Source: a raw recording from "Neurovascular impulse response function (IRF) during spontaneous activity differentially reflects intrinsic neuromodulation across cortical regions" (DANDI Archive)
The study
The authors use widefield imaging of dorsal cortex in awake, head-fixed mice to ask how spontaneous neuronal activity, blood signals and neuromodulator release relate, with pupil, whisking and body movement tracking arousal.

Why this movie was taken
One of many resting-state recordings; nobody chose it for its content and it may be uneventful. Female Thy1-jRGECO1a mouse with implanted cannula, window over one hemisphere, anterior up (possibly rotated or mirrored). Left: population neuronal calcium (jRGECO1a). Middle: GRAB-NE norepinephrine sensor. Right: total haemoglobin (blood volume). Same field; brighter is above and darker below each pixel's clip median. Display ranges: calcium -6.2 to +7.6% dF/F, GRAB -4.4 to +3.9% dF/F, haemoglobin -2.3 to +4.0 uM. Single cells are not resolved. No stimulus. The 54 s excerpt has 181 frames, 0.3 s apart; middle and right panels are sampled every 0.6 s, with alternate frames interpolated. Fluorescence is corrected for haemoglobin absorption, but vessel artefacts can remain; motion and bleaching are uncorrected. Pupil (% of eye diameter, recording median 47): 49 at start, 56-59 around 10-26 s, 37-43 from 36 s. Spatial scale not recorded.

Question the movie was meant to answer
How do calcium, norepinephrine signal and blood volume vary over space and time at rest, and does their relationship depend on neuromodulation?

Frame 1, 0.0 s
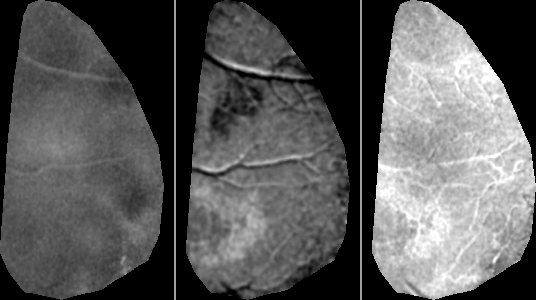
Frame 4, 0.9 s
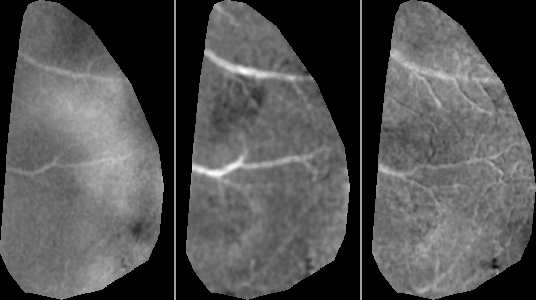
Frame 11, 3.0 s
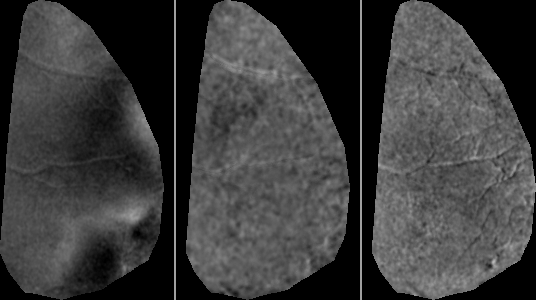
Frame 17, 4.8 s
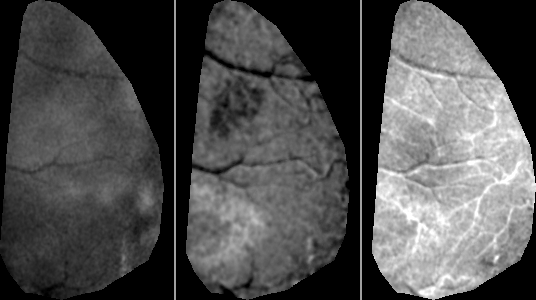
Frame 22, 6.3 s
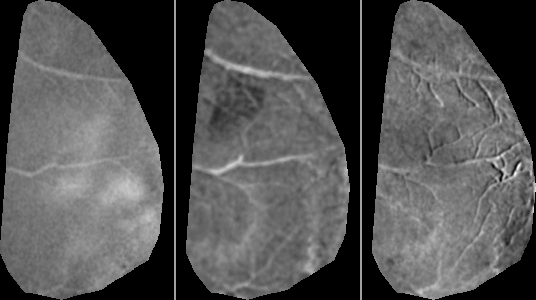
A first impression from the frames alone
Blood volume may pulse every 2.4-3 s (about 0.35-0.4 Hz) across arousal states. Seen: the notes and sheets place diffuse blood rises near 2.4, 4.8-5.4, 7.2, 10.8, 13.2, 16.2, 21.0, 24.0, 27.6, 30.0, 32.4-33.0, 38.4, 40.8, 43.2-43.8, 49.2 and 51.6 s. Many neighbouring intervals are 2.4-3 s, though there are gaps, and the rises at 10.8, 24.0 and 32.4 s are mainly central. The whole field fills and drains within 1-2 s, faster than a typical local dilation fades. Known: rodent arterial pressure has sympathetic (Mayer-type) waves at a few tenths of a hertz. Inference: a pressure or vascular-tone rhythm could sit under the local responses and explain the unusually fast drains, with norepinephrine state changing its size rather than its timing. The times were picked by eye, and breathing aliased by the 0.6 s sampling could imitate this.

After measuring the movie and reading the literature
Brain blood volume wavers together; regular pulse unproven
Blood volume across the mouse cortex rises and falls together within seconds, but once tested strictly the apparent 2.5-3 second pulse is no more than irregular fluctuation could give, and its cause was not measured.

The decisive test came out against a regular pulse. A distinct spectral bump near 0.385 Hz does not clear a strict red-noise null in this movie (p 0.084), and clears it in 1 of 6 movies, without correction for six tests (307, 0.306 Hz). Two needed tests cannot be run here: full-rate (10 Hz) haemoglobin, and comparison with breathing and arterial pressure.

What is seen is real blood-volume change over the whole window. The trace from true samples peaks near most of the reader's times. Yet smoothed noise gives the same mean spacing (2.59 vs 2.71 s), although intervals of 2.4-3.0 s are over-represented (0.63 vs 0.35). Simple AR1 noise leaves excess power in the band in 4 of 6 movies, but that null ignores the steep fall above 0.5 Hz that every movie shows. The band holds 29% of variance, and its phase is forgotten as quickly as in filtered noise. A 54 s clip could still hide a weak rhythm: a 0.3 uM sine was found only 39% of the time by the band test, and both recordings of this mouse have similar hump frequencies.

The firm part is synchrony. Thirds of the field correlate at 0.92-0.94, phase varies by about 12 degrees or less over most pixels, and hemispheres correlate at 0.97-0.98 in 3 of 3 bilateral movies. This fits published mouse bilateral coherence and does not tell pressure from arousal-linked drive.

Cause is untested. Calcium predicts the band out of sample in 1 of 5 movies; adding the NE signal raises this to 0.20-0.82. GRAB-NE is coherent with HbT in 4 of 5 sensor movies and not in the one mutant movie, but here the opposition is stronger on vessels than tissue (-0.84 vs -0.32 %/uM), so optical leakage may contribute. NE state did not alter band size in this movie (0.48 vs 0.51 uM); only slower swings look larger at small pupil.

Could processing make it? Interpolation and the clip median cannot create synchrony, and interpolated frames were dropped. Sampling every 0.6 s could fold breathing or heartbeat into the band, since pixel noise shows no clear low-pass; the near-empty range above 0.55 Hz argues against broad folding, not against a steady one. Motion is mostly at other frequencies, though one vessel component at 0.397 Hz tracks HbT. Taking 54 s from a 10-minute run also makes chance humps likely.

The nearest opened paper reports a 0.1-0.3 Hz oxygen component in awake mice. The source record does not mention a rhythm, and the paper was not found. I rate this ordinary.

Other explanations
1. A true pressure or vessel-tone (Mayer-type) rhythm: about 20%. For: global synchrony; AR1 excess; mouse telemetry papers use 0.15-0.6 Hz systolic pressure power as sympathetic index. Against: strict null 1 of 6. Missing test: pressure and breathing were not recorded, so it cannot be run.
2. Linear neural or NE drive filtered by vessels (a cause of the main explanation rather than its opposite). Calcium predicts held-out band HbT in 1 of 5 calcium movies (307, r 0.76); 0.04, 0.17, -0.05 and -0.52 in the other four. Calcium+NE gives 0.58, 0.49, 0.58, 0.82 and 0.20. Calcium-HbT band coherence is just above chance 0.63 in main (0.67), second 306 (0.64) and 307 (0.75); in both 306 movies HbT leads calcium by 90-121 degrees (or calcium opposes a later HbT change), in 307 calcium leads by 55.
3. NE link: GRAB-NE band coherence above its shift threshold in 4 of 5 sensor movies (0.60-0.84; second 306 at threshold 0.45), mutant 0.25 (0 of 1). NE leads HbT by 131-184 degrees. Against NE causing constriction: the trough mostly leads or meets the NE peak, and in the main movie the opposition is stronger at vessel pixels (slope -0.84 %/uM) than tissue (-0.32), as an optical vessel artefact would give. These predictors may thus carry HbT leakage.
4. Aliased breathing/heartbeat: about 10%. Pixel noise is nearly flat to 0.83 Hz, so the maps were not clearly low-passed and folding is possible. Low power above 0.55 Hz argues against broad folding but not a steady narrow rhythm. Needs 10 Hz data.
5. Motion: about 5%. Against: main edge peaks near 0.1-0.16 and 0.70 Hz; edge index vs HbT r 0.20. For: one vessel-pattern component peaks at 0.397 Hz and tracks HbT (r -0.61), and 332 has an edge peak near 0.41 Hz.

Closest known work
Nearest opened: PMC8282088 (passages): awake mouse cortical oxygen has 1/f-like power plus a band-limited 0.1-0.3 Hz component linked to vasomotion. Same kind; somewhat slower, local oxygen electrode rather than HbT. Left as new: only the slightly higher frequency in whole-field HbT, which the strict null does not support.
PMC7758068 (passages): mouse HbT spectra; bilateral coherence significant at all frequencies below 1 Hz. Same synchrony; focus on 0.1 and 0.01 Hz.
PMC4074138, PMC8906640 (passages): mouse systolic pressure 0.15-0.6 Hz band; no brain imaging.
PMC6893036 (passages): breathing near 2.5 Hz modulates arterial oxygen in awake mice.
PMC13138759, PMC12285523 (passages): vasomotion near 0.1 Hz.
PMC11177117 (passages): multichannel imaging system; no rhythm found in the passages.
PMC10592480 (passages): wide-field neural and haemodynamic imaging in awake mice; no such rhythm in the passages.
PMC8652350 (opened, search words unmatched): human Mayer waves.
Not opened: PMC5381445, 'Cerebral functional connectivity and Mayer waves in mice' (unavailable); known only by its reference in a check, so a lead; by title closest of all.

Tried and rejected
First conclusion of a real preferred timescale: withdrawn after a check. Clock: listed times fit 2.76 s with R 0.80 (null 95% 0.71), but were picked at peaks. NE/arousal changing size not timing: band envelope 0.48 vs 0.51 uM at large and small pupil, frequency 0.372 Hz in both, r -0.23, shift p 0.21; in the other five movies envelopes differ little except the mutant mouse, larger at large pupil (0.85 vs 0.50, over a 61-66% pupil range). HbT leak into full-rate calcium vessels as an anti-alias test: held-out r 0.23 and 0.53, too weak. AR1 null: too lenient for a steep-cutoff spectrum.

